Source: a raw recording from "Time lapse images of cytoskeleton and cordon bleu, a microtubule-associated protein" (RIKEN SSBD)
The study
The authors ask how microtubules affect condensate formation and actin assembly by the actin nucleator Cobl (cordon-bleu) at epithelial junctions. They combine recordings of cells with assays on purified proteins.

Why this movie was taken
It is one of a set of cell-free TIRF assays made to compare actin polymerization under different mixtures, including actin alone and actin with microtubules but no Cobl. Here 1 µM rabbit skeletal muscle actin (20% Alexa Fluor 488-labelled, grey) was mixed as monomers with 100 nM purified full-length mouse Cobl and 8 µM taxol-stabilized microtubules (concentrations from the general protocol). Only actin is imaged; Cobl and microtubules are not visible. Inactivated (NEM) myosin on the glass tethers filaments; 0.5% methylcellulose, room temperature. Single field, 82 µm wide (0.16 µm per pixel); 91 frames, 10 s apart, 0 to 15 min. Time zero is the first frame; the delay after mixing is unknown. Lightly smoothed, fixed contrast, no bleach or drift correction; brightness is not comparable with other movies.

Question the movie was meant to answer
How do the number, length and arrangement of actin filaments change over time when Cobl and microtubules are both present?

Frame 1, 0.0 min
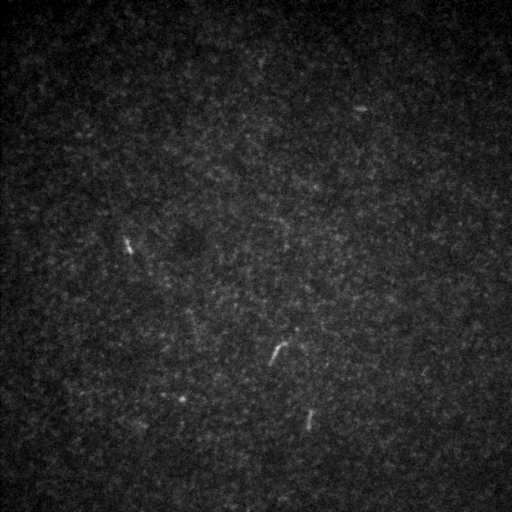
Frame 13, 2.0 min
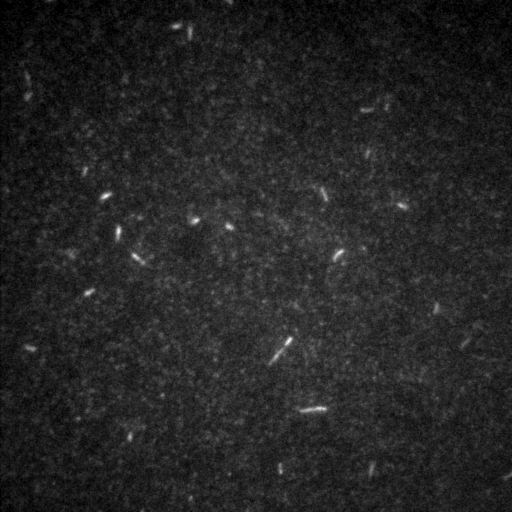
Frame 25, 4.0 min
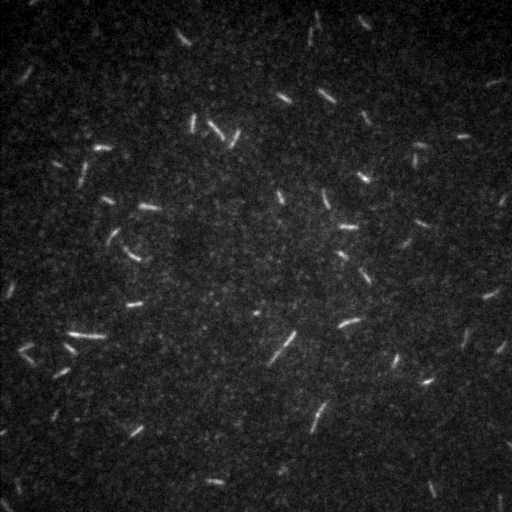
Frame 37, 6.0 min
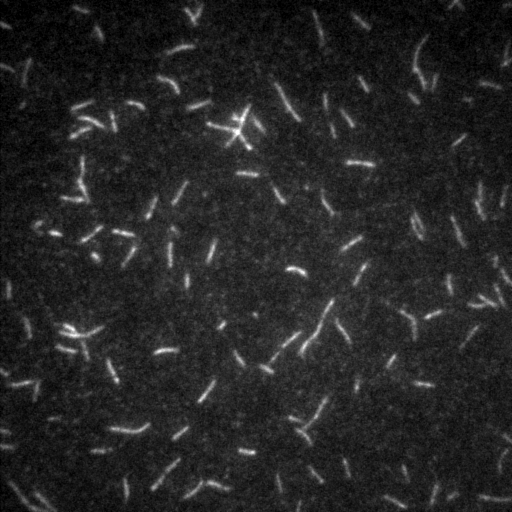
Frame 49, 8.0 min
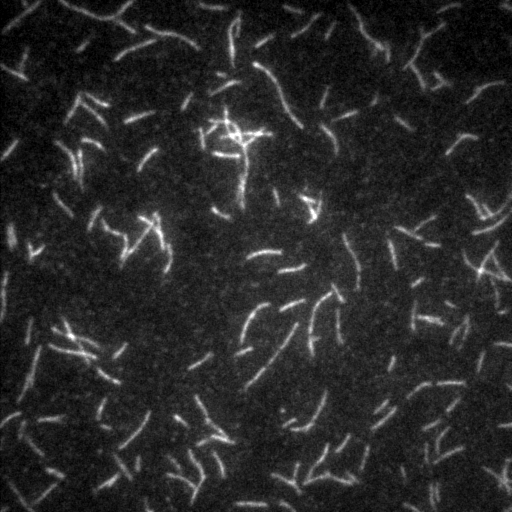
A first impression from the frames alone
Filament growth slows although surface filaments hold only a trivial share of the actin. Seen (earlier measurements): followed filaments slow from about 0.6 to 0.25 µm/min between 2-4 and 4-6 min, and separate filaments stay at 3-6 µm after 8 min while total length reaches about 1,960 µm. Known: F-actin holds about 370 subunits per µm, and 1 µM is about 600 molecules per cubic µm. Derived: 1,960 µm is about 0.7 million subunits, the actin in a solution layer only about 0.2 µm thick over this field. Surface assembly therefore cannot have used up the monomer. Either a much larger unseen filament pool grows in the bulk, or the visible ends are blocked (Cobl, NEM-myosin, tethering), or much of the actin is inactive. These predict different bulk states. The slowdown rests on two followed filaments.

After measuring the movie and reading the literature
Filaments land already grown; early slowdown does not repeat
In five cell-free movies many actin filaments reach the glass already about two micrometres long or more, with or without Cobl, whereas the reported early halving of growth speed rests on about five filaments and did not repeat in three other movies.

What cannot be tested comes first: no movie shows the bulk, the monomer or a fresh-monomer wash, so the cause of slow growth stays open. The source paper could not be read.

The reader's budget is right. The main movie ends with 1,629 µm of traced filament, the actin in about 0.15 µm of solution. TIRF shows only such a thin layer, so this is expected.

Where do the filaments come from? In the main movie, 144 of 179 first appearances in empty space at 3-9 min were already longer than 2 µm. In simulations with the same detector, filaments born on the glass did this in 3 of 146 cases, and filaments landing preformed in 126 of 156. My first rule was biased against glass-born filaments and has been replaced. Arrivals above 2 µm occur in all five usable movies, including actin alone (232 of 344 at 7-15 min). Length at first sight rises clearly in four; MTcobl3 rises only to 2.1 µm and then drops. Growth in solution followed by capture is the likely reading, but re-landing of detached filaments is not excluded and the bulk share was not measured.

The early slowdown is weak: 4 of 5 main-movie filaments slowed (p=0.12), but only 7 of 22 in three other movies. The central filament is two overlapping objects, and the lower neighbour's intervals overlap. Main-movie medians run 0.59, 0.30, 0.38, 0.41 and 0.42 µm/min from 2 to 12 min.

Some results go against 'no slowdown'. Growth falls with time in MTcobl1, MTcobl3 and MT2 and weakly in the main movie; the fastest filaments also slow a little. Actin alone shows no fall, but that is one movie. Injected filaments show the tracker is accurate, though few are recovered after 10 min. Late depletion, stalled ends and selection of isolated filaments all remain possible. Bleaching is mild (6-22%), its effect on length untested.

Projection is not a concern in a single TIRF plane, but the thin optical section itself creates the gap between visible and total actin, and lets filaments appear suddenly. Light smoothing and overlap can create composite filaments, as with the central one.

Growth near 0.3-0.55 µm/min among growers, in all five movies, is below about 1.65 expected, so Cobl is not required. Constant growth with pauses on NEM-myosin is known (PMC4375888). Ordinary result, low score.

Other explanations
1. Monomer depletion by a bulk pool (about 35% as a contributor to late decline). For: arrivals preformed; slope falls with time in MTcobl1, MTcobl3 and MT2, weakly in main; p90 falls from 4-8 to 8-15 min in those four (main 0.60 to 0.52, MTcobl3 0.49 to 0.42, MTcobl1 0.43 to 0.30, MT2 0.55 to 0.40); one paired test, MTcobl3 6-8 to 8-10 min, 21 of 30 slowed, p=0.04, uncorrected among 26. Background rises late (main 33 to 53) but is uncalibrated. Against: total surface length rises to 14-15 min, though arrivals feed it; no decline in ctrl1; half-versus-half within tracks is not significant in any movie (p=0.10-0.81). Depletion does not explain slow growth from the first minutes unless much was consumed before imaging.
2. Stalled or blocked ends: NEM-myosin, sticking, pauses, pointed ends (about 35% as why many filaments do not lengthen). For: growers and near-zero filaments coexist in all five; share above 0.2 µm/min goes 0.81, 0.62, 0.45 in main, 0.73, 0.64, 0.49 in MTcobl3, 0.67 to 0.36 in MT2. Against: ctrl1 does not fall (0.50, 0.53, 0.60). Near-constant grower speed is weak evidence, because a cut at 0.2 partly forces it and p90 does fall. Late tracks are a selected few.
3. Cobl caps, sequesters or severs (about 10%). For: MTcobl1 grows least (0.32, 0.41, 0.09 growing). Against: MTcobl2 and 3 do not share this; ctrl1 and MT2 are also slow. No Cobl-without-microtubule movie was available.
4. Inactive or poorly polymerizing actin: cannot tell; fits slow growth in all five.
5. Bleaching or fading length: brightness loss 6-22%; could hide a little growth. Untested.

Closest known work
Nearest: PMC4375888 (opened by passages). Same: single labelled actin filaments on NEM-myosin in TIRF; barbed ends grow at constant velocity with occasional pauses, pointed ends are mostly non-elongating; it cites earlier TIRF pauses. Differs: no Cobl or microtubules, and near-textbook rates (k_on 11 per µM per s on NEM-myosin), faster than here. Left as new: nothing mechanistic, only the same mixed behaviour at a slower pace in this mixture.
PMC10216264 (opened by passages): crowders change elongation; scored only until filaments overlap. Differs: other crowders, short window.
PMC5753033 (opened by passages): soluble WAVE1 WH2 slows elongation, WH2-actin adding about fivefold more slowly. Differs: not Cobl.
PMC4559358 (opened by passages): Cobl nucleates through WH2 domains, and a human C-terminal fragment severs. Differs: no filament growth curves.
No paper reporting landing lengths was found in one search.

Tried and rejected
Strict first-appearance rule: rejected, since it caught 1 of 405 injected glass-born filaments. Frame-wide component length: confounded by arrivals and crossings. Nearest-component length for the two named filaments: breaks when others land on them. Constant grower speed as proof against depletion: withdrawn, since thresholding partly forces it. Longer filaments growing slower: not found (rho 0.15-0.28, positive). ctrl3: excluded. Background as bulk readout: uncalibrated.

